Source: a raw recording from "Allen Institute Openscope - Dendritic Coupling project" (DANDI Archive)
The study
The authors image two depths of visual cortex at once in awake mice, to test whether coupling between apical dendrites and cell bodies of pyramidal neurons depends on how well visual input matches predictions. Mice were habituated to Gabor sequences and natural movies, whose patterns were violated in later sessions.

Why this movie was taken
It is one excerpt of many recordings, not chosen for its content, and may be uneventful. Head-fixed female mouse 647715 (Rbp4-Cre;Camk2a-tTA;Ai93, 151 days old), free to run on a wheel; posteromedial visual area. Layer 5 pyramidal neurons express GCaMP6f (grey, brighter when calcium rises). Left: nominal depth 12 µm, aimed at apical dendrites. Right: 302 µm, aimed at cell bodies. Contrast is fixed but set separately per panel (gamma 0.7); a bright cell can ghost at the same spot in the other panel. Habitual forward movies: 'Touch of Evil' 0.7-9.7 s, 'worms' 10.7-19.7, 'Touch of Evil' 20.7-29.7 and 30.7-39.8, 'flower' 40.8-49.8; blank screen between. Mean running speed is 0 cm/s until the last 2.5 s (1 cm/s). Motion-corrected and denoised by the authors; 9.5 Hz, three raw frames averaged per frame (about 0.3 s), so fast events are blurred. 160 frames, 50.12 s; scale not recorded; possibly rotated or mirrored.

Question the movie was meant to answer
How does calcium activity in each plane vary over time during familiar movies and blank intervals, and is it related between the two planes?

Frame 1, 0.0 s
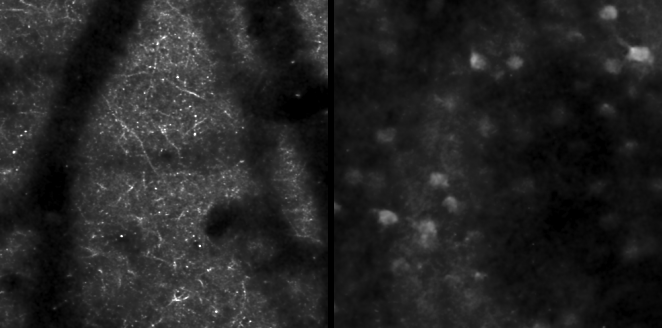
Layer 5 pyramidal neurons are filmed at two levels of their own architecture. Their cell bodies sit deep in the cortex and send apical dendrites up to branch as tufts in layer 1, where feedback from other areas arrives; the soma and basal dendrites gather more local and feedforward input. In other work, back-propagating spikes and dendritic calcium spikes let these two compartments influence each other. GCaMP6f reports calcium entering during spikes, and the experiment asks whether this coupling changes when familiar visual sequences are kept or violated; here the sequences are habitual.

The superficial plane shows a dense mesh of thin processes and bright puncta, probably dendritic segments and branches cut in cross-section, perhaps with some layer 5 axons. Surface blood vessels, which lack indicator, interrupt it as dark branching bands. In the deep plane, scattered somata stand out, one near the edge with a process leaving it, while many others are barely above background.

The mouse is still and the screen blank, just before the first movie. The few brighter somata may be active or simply express more indicator; one frame cannot say, nor which tuft belongs to which cell body.

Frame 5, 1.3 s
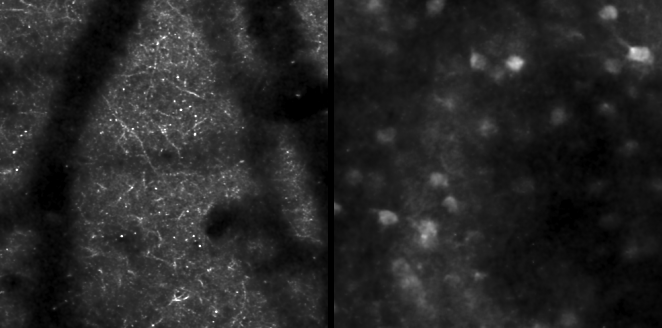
A small set of layer 5 neurons has become active just after 'Touch of Evil' began at 0.7 s. Between 0.9 and 1.3 s, GCaMP6f brightens in the right cell of the upper pair, in two somata at the top edge, in a cell that had been almost lost in the background, and in a faint cluster at lower left. Calcium probably entered during bursts of spikes driven by the movie's onset, since these separate cells rise almost together while the mouse is still. One onset cannot rule out a spontaneous shared event.

The response is selective: the brightest soma, with its visible process, and most of the other bright cells hardly change. Their brightness may therefore owe more to indicator level or steady firing than to this stimulus.

In the superficial plane, the long branches hold steady and only a few isolated puncta gain a little. Somatic firing here has no obvious tuft counterpart, though the tufts of these cells may lie outside the field, or their spiking may be too sparse to carry calcium that far.

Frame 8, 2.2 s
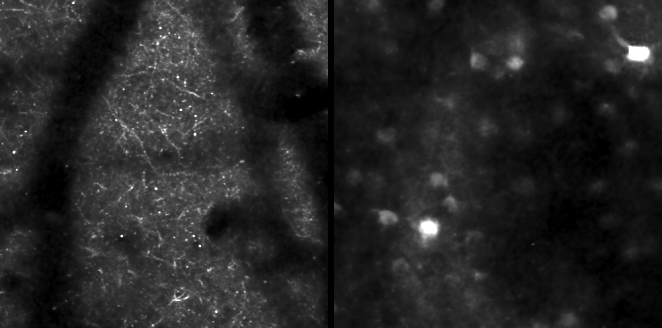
The layer 5 population's activity passes from one small group of cells to another as the movie plays on. The onset responders lose calcium signal: the right cell of the upper pair dims by 1.9 s, and the faint cluster at lower left fades. Between 1.6 and 1.9 s, two widely separated somata surge, the edge cell with its visible process and one within the lower-left clump, and both stay bright at 2.2 s. Such steep, sustained rises probably reflect spike bursts. The edge cell's process brightens with its soma, so calcium also rises in that neurite. This cell is therefore active, not merely rich in indicator, though its onset is too late to tie to movie start alone.

In the superficial plane, two structures beside the right-hand vessels brighten at about 1.9 s. One, at the edge cell's position, repeats that soma's outline and is probably its ghost. The other is a short dendritic segment with no bright soma below it, so it is probably real calcium, and it is already fading at 2.2 s. It rises in the same frame as the edge cell, but one coincidence does not show that it belongs to that cell.

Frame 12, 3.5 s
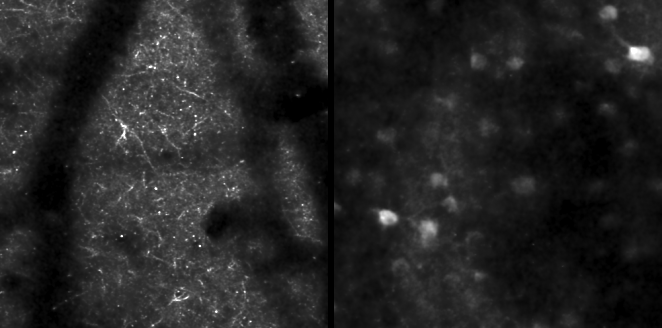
Layer 5 activity keeps moving between individual cells, and one superficial dendrite now has its own calcium event. The bright soma in the lower-left clump dims through 2.5 and 2.8 s, as GCaMP6f signal decays once spiking slows. Its left-hand neighbour surges by 2.8 s, stays high at 3.2 s and is already fading at 3.5 s, so it probably fired a brief burst. These adjacent cells fire in turn, which argues against a single shared drive, though the movie content could recruit each separately. The edge cell declines more slowly.

In the superficial plane, a branched dendrite beside the large vessel lights up abruptly at 3.5 s, and two short segments farther up the mesh brighten in the same frame. Separate pieces rising together fit a tuft-wide event in one neuron, from a dendritic calcium spike or back-propagating bursts. No bright soma lies at these spots below, so a ghost is unlikely. A faint cell right of centre begins to rise in this frame too and is a candidate parent, though common input would look the same. By contrast, the superficial patch at the edge cell's position fades with that soma, strengthening the ghost reading.

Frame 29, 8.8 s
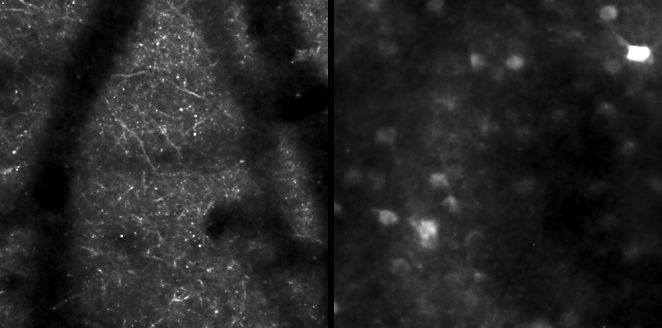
Layer 5 cells mostly quieten through the middle of the familiar movie, then several rise again before it ends. The branched dendrite and the faint cell right of centre both peak at 3.8 s. By 4.1 s the dendrite has lost nearly all its extra signal while the soma fades more slowly, so the dendritic event was brief, probably one dendritic spike or a short burst of back-propagating spikes.

Isolated firing continues: a soma in the upper left brightens at 6.0-6.3 s, and as it falls one flank of the edge cell surges at 6.6 s, perhaps an abutting neighbour; both are falling by 6.9 s. The edge cell then surges with its process by 8.5 s and is joined at 8.8 s by the right cell of the upper pair and the lower-left clump, probably through spike bursts. The movie is still running and the mouse still, so neither screen offset nor running explains this.

A superficial patch reappears at the edge cell's position, again consistent with ghosting. The short segment that flashed with this cell at 1.9 s gains only weakly, as does one across the large vessel, and most dendrites stay steady.

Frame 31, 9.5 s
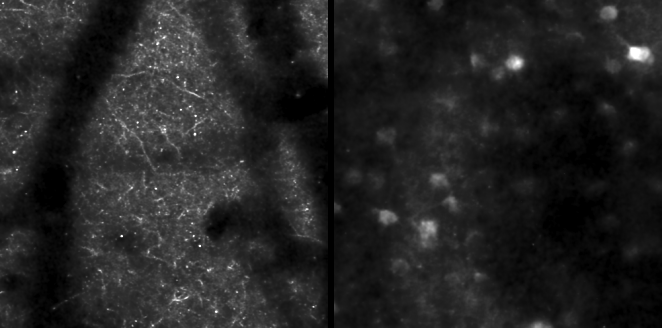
Activity passes to another set of layer 5 cells in the last second of 'Touch of Evil'. The right cell of the upper pair, only modestly raised at 8.8 s, surges by 9.1 s together with a dim neighbour just below it, a soma at the top edge and a soma at the bottom edge. All remain raised at 9.5 s, probably after near-simultaneous spike bursts. Shared input could recruit them together, though for the touching pair some signal may spill from the brighter cell into its neighbour. The movie runs until 9.7 s, so these are not offset responses.

The edge cell and its process dim over the same interval, as does the lower-left clump, so calcium is probably being cleared after their bursts slowed.

Superficially, the patch at the edge cell's position fades with that soma, again favouring a ghost. Most other dendrites stay steady, and the new somatic surge has no clear tuft counterpart in view.

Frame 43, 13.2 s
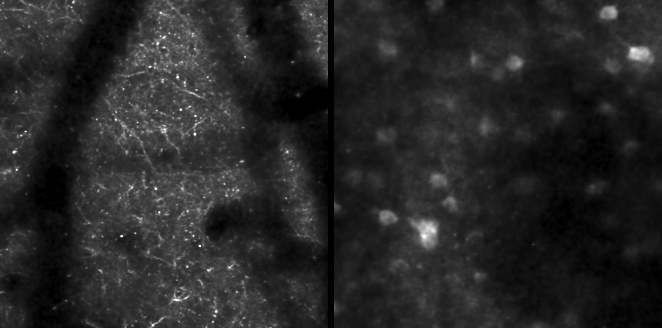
Layer 5 activity falls back across the blank interval, then a different set of cells fires a few seconds into 'worms'. The right cell of the upper pair and the bottom-edge soma lose most of their extra GCaMP6f signal by 10.7 s, as expected if spiking slowed and calcium was cleared. 'Worms' onset brings no broad somatic response like the small one seen with the first movie.

At 11.7 s a soma in the upper centre surges just as an upper-mesh branch flashes; both are still raised at 12.0 s and nearly back to baseline by 12.3 s. This is not the faint cell right of centre, which stays quiet. No bright soma lies beneath the branch, so it is probably real dendritic calcium. Shared onset and decay fit coupling within one neuron, but this is a single coincidence.

The lower-left clump then fires in order: its lower cell rises by 12.6 s and its upper soma surges, with a short process, by 13.2 s, while an upper-left soma and faint cells on the right also rise, probably through bursts recruited by movie content or shared internal drive. Superficially, puncta beside the small vessel had brightened by 10.7 s, too close to movie start to assign.

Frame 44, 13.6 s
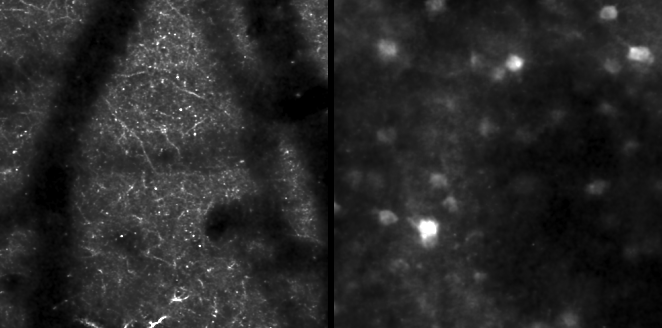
A layer 5 burst involving several cells now coincides with strong calcium in superficial dendrites, nearly 3 s into 'worms' with the mouse still. The right cell of the upper pair surges again with its dim lower neighbour and the top-edge soma, the same cells that rose at 9.1 s under a different movie. Their recurrence makes shared input or a common internal state more plausible. The bottom-edge soma of 9.1 s stays quiet, however; a second one farther right rises instead, so membership is only partly fixed. The upper-left soma keeps rising, while activity in the lower-left clump concentrates in one very bright soma, probably still spiking; its lower neighbour dims.

Superficially, branched dendrites along the bottom, already slightly raised at 13.2 s, brighten sharply. No comparably bright somata occupy those positions below, so ghosting is unlikely. Several segments rise together, consistent with a dendritic calcium spike or back-propagating spikes spreading through one or more tufts. Their two-step rise matches the upper-left soma best, which makes that cell one candidate parent, but several cells fire at once, no branch can be traced to a soma, and most of the mesh stays steady.

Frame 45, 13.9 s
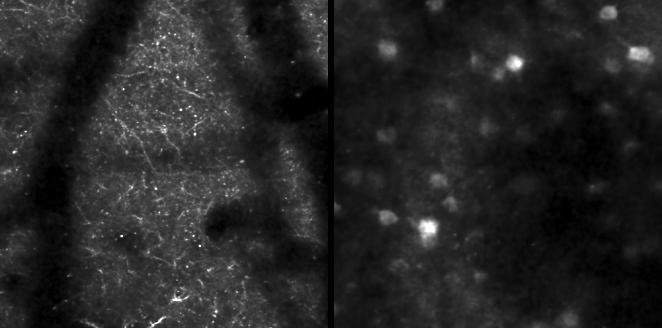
The layer 5 burst is past its peak, and calcium is beginning to fall in both compartments while 'worms' continues and the mouse stays still. The very bright soma of the lower-left clump dims with its short process, so its spiking has probably slowed enough for clearance to outpace calcium entry. A faint soma well to the right falls faster, most of the way back to background, as expected after a smaller or earlier burst. The upper-left and top-edge somata also ease. The right cell of the upper pair and the right-hand bottom-edge soma hold their level, and the lower neighbour slips slightly, so the group no longer moves quite as one.

Superficially, the bottom dendrites lose some signal but remain clearly brighter than the surrounding mesh, and no new branches join them. A sharp rise followed by slower decay fits one brief dendritic event, though GCaMP6f's own decay outlasts the underlying calcium. Because indicator decay can look alike in unrelated cells, this shared decline adds little to the case for coupling.

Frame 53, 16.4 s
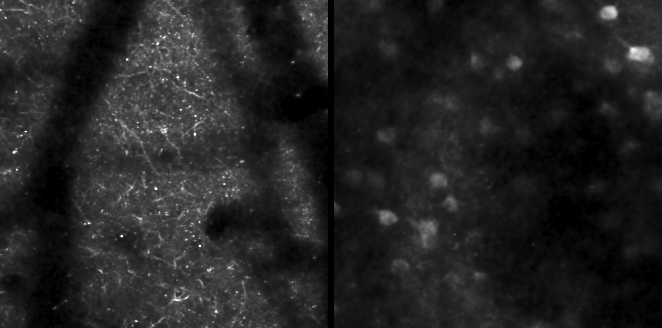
The shared layer 5 burst ends, and firing passes to single cells while 'worms' continues and the mouse stays still. By 14.8 s GCaMP6f signal has fallen steeply in the bright soma of the lower-left clump, the upper-left soma, the right cell of the upper pair with its lower neighbour, and the right-hand bottom-edge soma, probably because spiking stopped and calcium was cleared. The bottom dendrites fade sooner, having lost most of their extra signal by 14.2 s while the right cell of the upper pair is still bright. Thin processes can clear calcium faster than somata, so this neither supports nor excludes a common event.

The soma next to the edge cell then surges almost alone, rising at 14.8 s, peaking at 15.1 s and decaying gradually through 16.4 s, as after one brief burst. A superficial patch at its position comes and goes with it inside a blood vessel, where no dendrite should glow, so it is almost certainly a ghost. At 16.4 s a soma at the right margin rises without a clear tuft counterpart, while a few superficial puncta brighten elsewhere.

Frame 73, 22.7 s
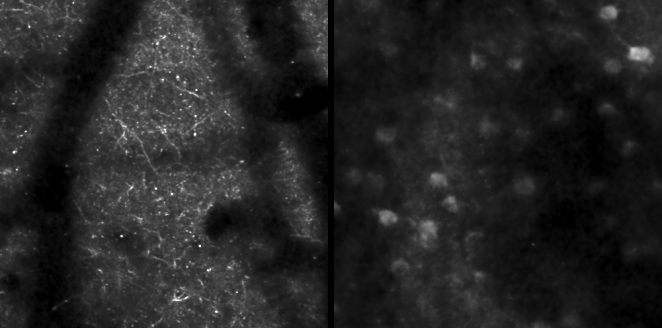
The branched dendrite beside the large vessel and the faint cell right of centre fire together again, about 0.7 s after 'Touch of Evil' restarts at 20.7 s. Both are quiet at 20.5 s, both rise at 21.4 s and both peak at 21.8 s. It is the same branch that flashed at 3.5 s, and the same two short segments above it light up with it, so these pieces probably belong to one tuft. The dendrite falls first; by 22.7 s both have lost most of their extra GCaMP6f signal. No bright soma lies beneath the branch, so a ghost is unlikely. A repeated pairing with shared onset favours coupling within one neuron, though common input to two cells is not excluded.

Earlier, the edge cell fires late in 'worms', from 18.6 s, and a thin process across the large vessel lights up at 18.9-19.2 s, then is gone by 19.5 s. A lower-left soma brightens at 19.5 s and the right-hand bottom-edge soma at 20.8-21.1 s, close to movie onset. Otherwise the population is quiet: the right-margin soma and the right cell of the upper pair fade by 18.6 s, and the edge cell declines across the blank and the restart.

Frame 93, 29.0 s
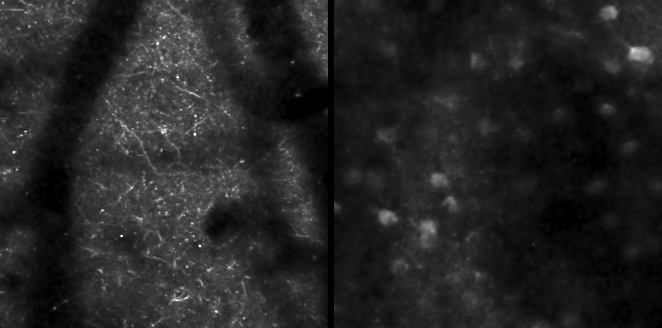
Layer 5 firing becomes sparse and sequential as the repeat of 'Touch of Evil' continues, with two separate dendritic events. The right cell of the upper pair brightens at 24.3-24.6 s with little change in its lower neighbour, so that grouping is not fixed and spill between the two must be small; two faint right-hand somata rise with it. At 25.5-25.8 s one lower-left clump soma fires strongly, probably in a burst, and segments beside and across the large vessel brighten in step, then fade by 26.2 s while the soma decays more slowly.

A second tuft-like event follows at once. Three well-separated superficial segments rise at 26.2 s, peak together at 26.5 s and are nearly gone at 26.8 s, exactly when a soma low in the field has its only strong surge. No bright soma lies beneath any of these segments, so this is probably real dendritic calcium. In both cases coupling or common input could explain the timing, and no connection is traceable.

The group rise seen about 8 s into the first showing is not evident at the matching time here. Movie content alone therefore does not fix this firing; internal state or trial-to-trial variability probably contributes.

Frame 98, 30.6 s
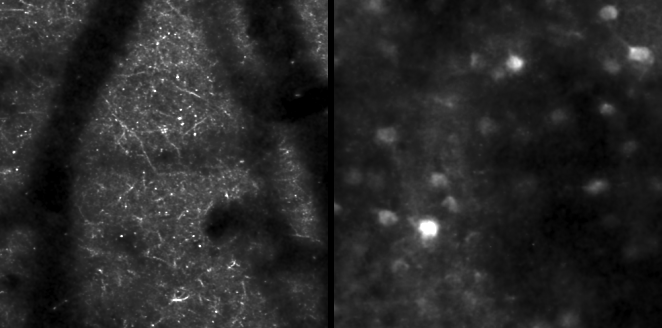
A synchronous layer 5 event ends the quiet spell, around the end of the one-second blank before 'Touch of Evil' restarts. The lower-left clump soma, one top-edge soma and, faintly, the right cell of the upper pair start to rise at 30.3 s. By 30.6 s the clump soma and the upper-pair cell surge, the cell's lower neighbour and the right-hand bottom-edge soma gain, and a faint soma well to the right and an upper-left soma brighten. Several of these cells rose together at 13.6 s during 'worms', although the upper-left soma is a different one and the second top-edge soma stays quiet. A loosely recurring assembly with shared input or a common internal state is plausible. The early start favours internal drive or a delayed offset effect, but the averaged last frame may include the 30.7 s movie onset. Just after movie offset, at 29.9 s, only one right-hand soma fires clearly.

Superficially, a lower branch, a nearby bottom segment and a few upper-mesh puncta brighten at 30.6 s. No bright somata lie beneath them, so this is probably real calcium. The timing again suggests coupling or common input, but parentage is unresolved.

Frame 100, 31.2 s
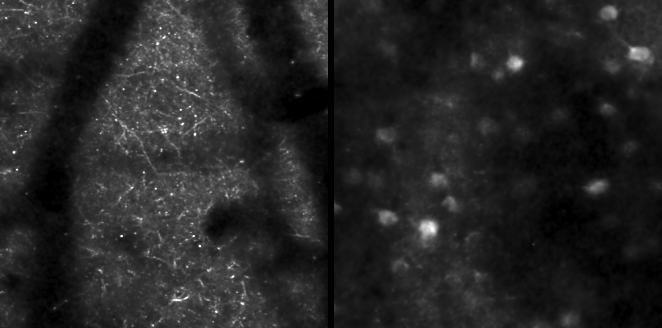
The synchronous layer 5 event peaks as 'Touch of Evil' starts again and is ending by 31.2 s. The lower-left clump soma holds near its peak at 30.9 s. The right cell of the upper pair, its lower neighbour and the upper-left soma edge higher, and the right-hand bottom-edge soma and the faint soma well to the right rise substantially; all but the last then drop clearly by 31.2 s. Every one of these cells was already rising before or around the 30.7 s onset, and no new group joins afterwards. A drive that began in the blank therefore explains most of it, with indicator rise time carrying the peak past onset, though averaging cannot exclude a movie-evoked addition. The far-right soma, which stays high longest, is the best candidate for that.

Superficially, the upper-mesh puncta brighten further, peak at 30.9 s and fall by 31.2 s, and the lower branch and bottom segment follow. The puncta rise and fall with the far-right soma, though they fade a little sooner. Dendritic calcium thus broadly follows the somatic event, but shared timing still cannot distinguish coupling from common input.

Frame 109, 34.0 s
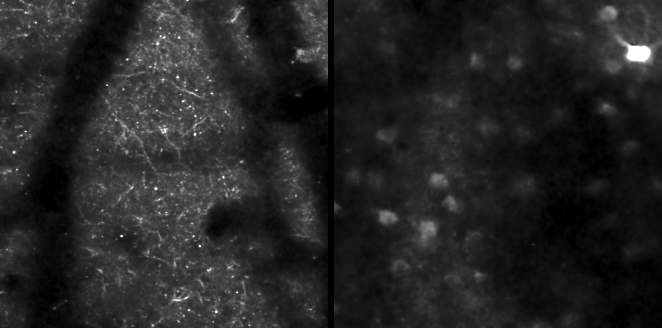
The layer 5 assembly falls silent, then single cells fire in turn as 'Touch of Evil' continues and the mouse stays still. By 32.2 s the right cell of the upper pair, the lower-left clump and the far-right soma have lost most of their extra GCaMP6f signal, so that soma's firing was brief.

At 32.5-32.8 s the faint cell right of centre rises while the branched dendrite near the large vessel flashes. The dendrite fades quickly from 33.1 s, and the soma more slowly. This is the same branch, with one of its partner segments, that rose with this cell at 3.5 and 21.4-21.8 s. Three pairings with onsets in the same frame strengthen the case for one neuron, although common input remains possible.

Between 33.4 and 34.0 s the edge cell surges to display saturation, revealing a second process, probably as intense bursting drives calcium into its neurites. The superficial patch above it repeats the soma's outline and is a ghost. The short segment that flashed with this cell at 1.9 s brightens again at 34.0 s, with no bright soma beneath it, so it is probably real dendritic calcium and perhaps part of this cell's own tuft.

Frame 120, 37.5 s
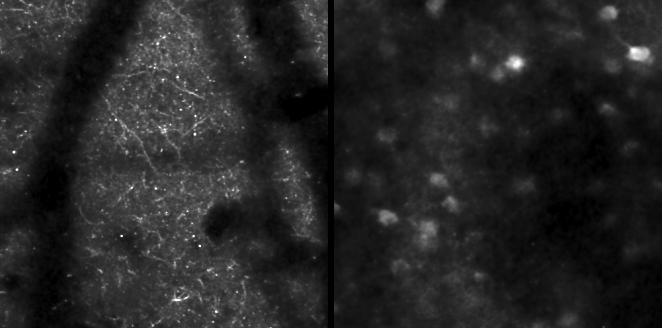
Layer 5 firing shifts from one intensely active cell back to a recurring group as the third 'Touch of Evil' showing continues. The edge cell's GCaMP6f signal drops below saturation by about 35.0 s and then declines slowly, its second process fading, as expected if bursting slowed and a large calcium load was cleared. Superficially, the short segment paired with it is back to baseline by 34.7 s, while the ghost fades along with the soma.

The faint cell right of centre surges at 35.9 s, at least as strongly as at 32.8 s, yet its branched dendrite and partner segments stay flat. A missed flash is unlikely, since the branch stayed lit for two or more frames each time before. If they are one neuron, this burst failed to invade the tuft. That would fit reports from primary visual cortex that about 40% of layer 5 somatic events attenuate on the way to the tuft, while tuft events rarely occur without the soma (PMC6974354).

At 37.5 s the right cell of the upper pair surges with its lower neighbour, a top-edge soma and, weakly, the right-hand bottom-edge soma. Shared input probably recruits them. A few superficial puncta gain modestly, but most of the mesh stays steady.

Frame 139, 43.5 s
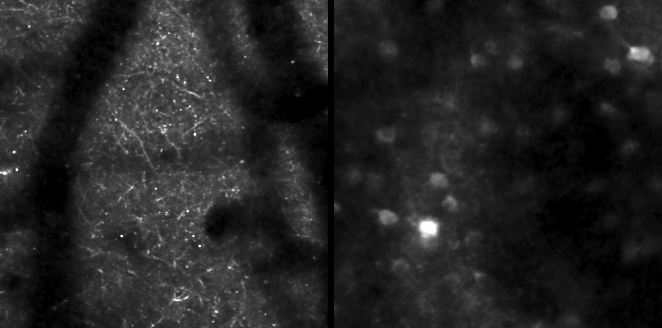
The layer 5 population quietens through the blank, a few single cells fire in turn as 'flower' begins, then one cell fires intensely. The 37.5 s group event ends quickly: the lower neighbour and top-edge soma lose most of their extra GCaMP6f signal by 38.5 s, and the right cell of the upper pair decays more gradually to about 39.4 s. One right-margin soma rises at 40.3 s, during the blank, and is dim by 41.6 s, so a delayed offset response or spontaneous firing could explain it. 'Flower' onset at 40.8 s recruits no broad response, but one upper-left soma surges at 41.3 s and a second, higher one at 41.9 s. The first may be movie-driven; the second is too late to tie to onset alone.

By 43.5 s a lower-left clump soma saturates, probably through a strong burst. The upper-pair cells stay dim, so this cell can fire without that group.

Superficially, a short segment across the large vessel brightens at 43.5 s, as it did with the same soma at 25.8 s, with no bright soma beneath. It was not lit by this soma's surges at 13.6 and 30.6 s, so the pairing is inconsistent; partial coupling or common input remains possible.

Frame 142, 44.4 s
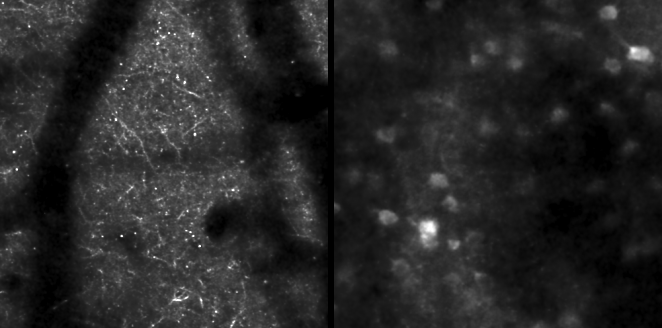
Layer 5 firing spreads from one intensely active cell to several others about 3 s into 'flower', with the mouse still. The lower-left clump soma stays saturated through 44.1 s, then its GCaMP6f signal begins to drop, probably as its burst slows and clearance takes over. The cell touching it below brightens from 43.5 to 44.1 s, well beyond its level in earlier bursts that saturated the upper soma to the same degree, so it has probably fired rather than merely receiving spilled light. At 44.4 s a small, separate soma nearby surges within one frame, a dim soma near the top and a faint upper-right soma rise, and the cell beside the edge cell gains modestly. Movie content or common internal drive could recruit these scattered cells.

Superficially, the segment across the large vessel loses most of its signal by 44.1 s, sooner than the clump soma, while puncta beside the small vessel and many others in the mesh brighten by 44.4 s. So many small gains at once, with fine structure in both planes starting to look different, suggest that the focal plane is beginning to shift, so weak rises from here on need caution.

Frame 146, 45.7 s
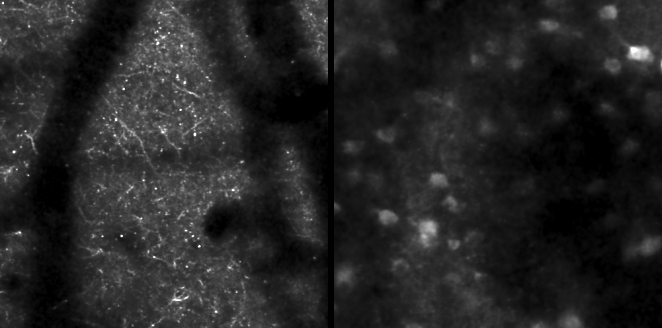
Layer 5 firing keeps passing to new cells as 'flower' continues, while the earlier bursts subside. GCaMP6f signal falls steadily in the lower-left clump soma and more slowly in the touching neighbour below it. The small separate soma peaks at 44.8 s and declines from 45.1 s, as after a short burst. A lower-left margin soma brightens at 44.8 s, the left-hand bottom-edge soma at 45.1 s, the edge cell and a second soma up the left margin at 45.4 s, and the right-hand bottom-edge soma, a top soma, a blurred right-margin soma and a cell cut off by the right border by 45.7 s. This staggered recruitment fits changing movie input or internal drive better than one synchronous event. A small focal shift is under way in both planes, however, and could exaggerate cells that merely come into focus, especially the top soma.

Superficially, a branched dendrite and a short segment across the large vessel light up at 44.8 s and, after a dip, are bright again at 45.7 s, closely following the lower-left margin soma. Repeated matching within one interval suggests coupling or common input. No bright soma lay beneath at their onset, so a ghost is unlikely, but parentage is unresolved. A thin bottom process fades by 45.1 s.

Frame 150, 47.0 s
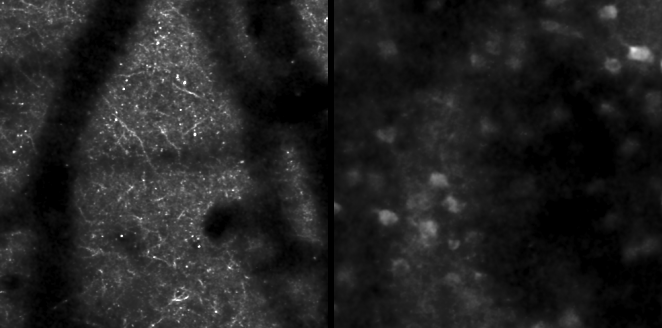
Layer 5 activity subsides after the staggered bursts, apart from brief rises at the right edge and a weaker event among the lower-left cells, as 'flower' continues and the mouse stays still. GCaMP6f signal falls in the clump soma and, more markedly, in its touching neighbour. The lower-left margin soma has lost about half of its extra signal by 46.3 s and most of it by 47.0 s, and the top and blurred right-margin somata fade too, probably because their bursts were short and calcium is being cleared. A cell cut off by the right border peaks at 46.0 s and another right-margin soma at 46.3 s.

At 46.3 s a broad, diffuse patch rises above the clump, peaks near 46.7 s and starts to fade by 47.0 s. Its soft outline suggests an out-of-focus soma or local neuropil. The small soma beside it gains slightly at 47.0 s. The top soma settles well above its earlier level, as expected if the focal plane has shifted toward it.

Superficially, the branched dendrite across the large vessel dims sharply by 46.0 s, while the lower-left margin soma starts a slower fall. That fits coupling or common input, though similar decay alone cannot link them. Most dendrites stay steady.

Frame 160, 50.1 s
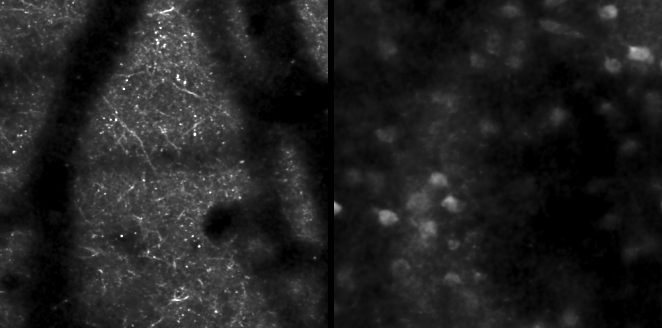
Layer 5 firing continues as brief, shifting bursts through the end of 'flower' and into the blank. The soma beside the edge cell surges at 47.3 s and the uppermost clump soma at 47.6 s; both dim by 47.9 s and lose most of their extra GCaMP6f signal by 48.5 s. Slow walking is recorded only in the final 2.5 s, so arousal or movement could contribute to the second, but the first starts slightly earlier and the rest of the population does not follow. A faint group near the top rises only briefly at 48.5 s. A left-margin soma and two cells at the right border brighten at 49.5 s, before the screen blanks at 49.8 s.

Superficially, a bottom branch brightens clearly at 47.3-47.6 s, in step with these two somata, and a segment across the large vessel brightens at 49.5 s. A top-edge dendrite flashes at 50.1 s as a faint upper-right soma rises modestly, while the faint cell right of centre stays dark. Movie offset, walking or coupling could explain that last match. Fine structure in both planes still differs from before about 43 s, so the focal change has lasted. The two planes have coincided repeatedly, but no dendrite could be traced to its soma.

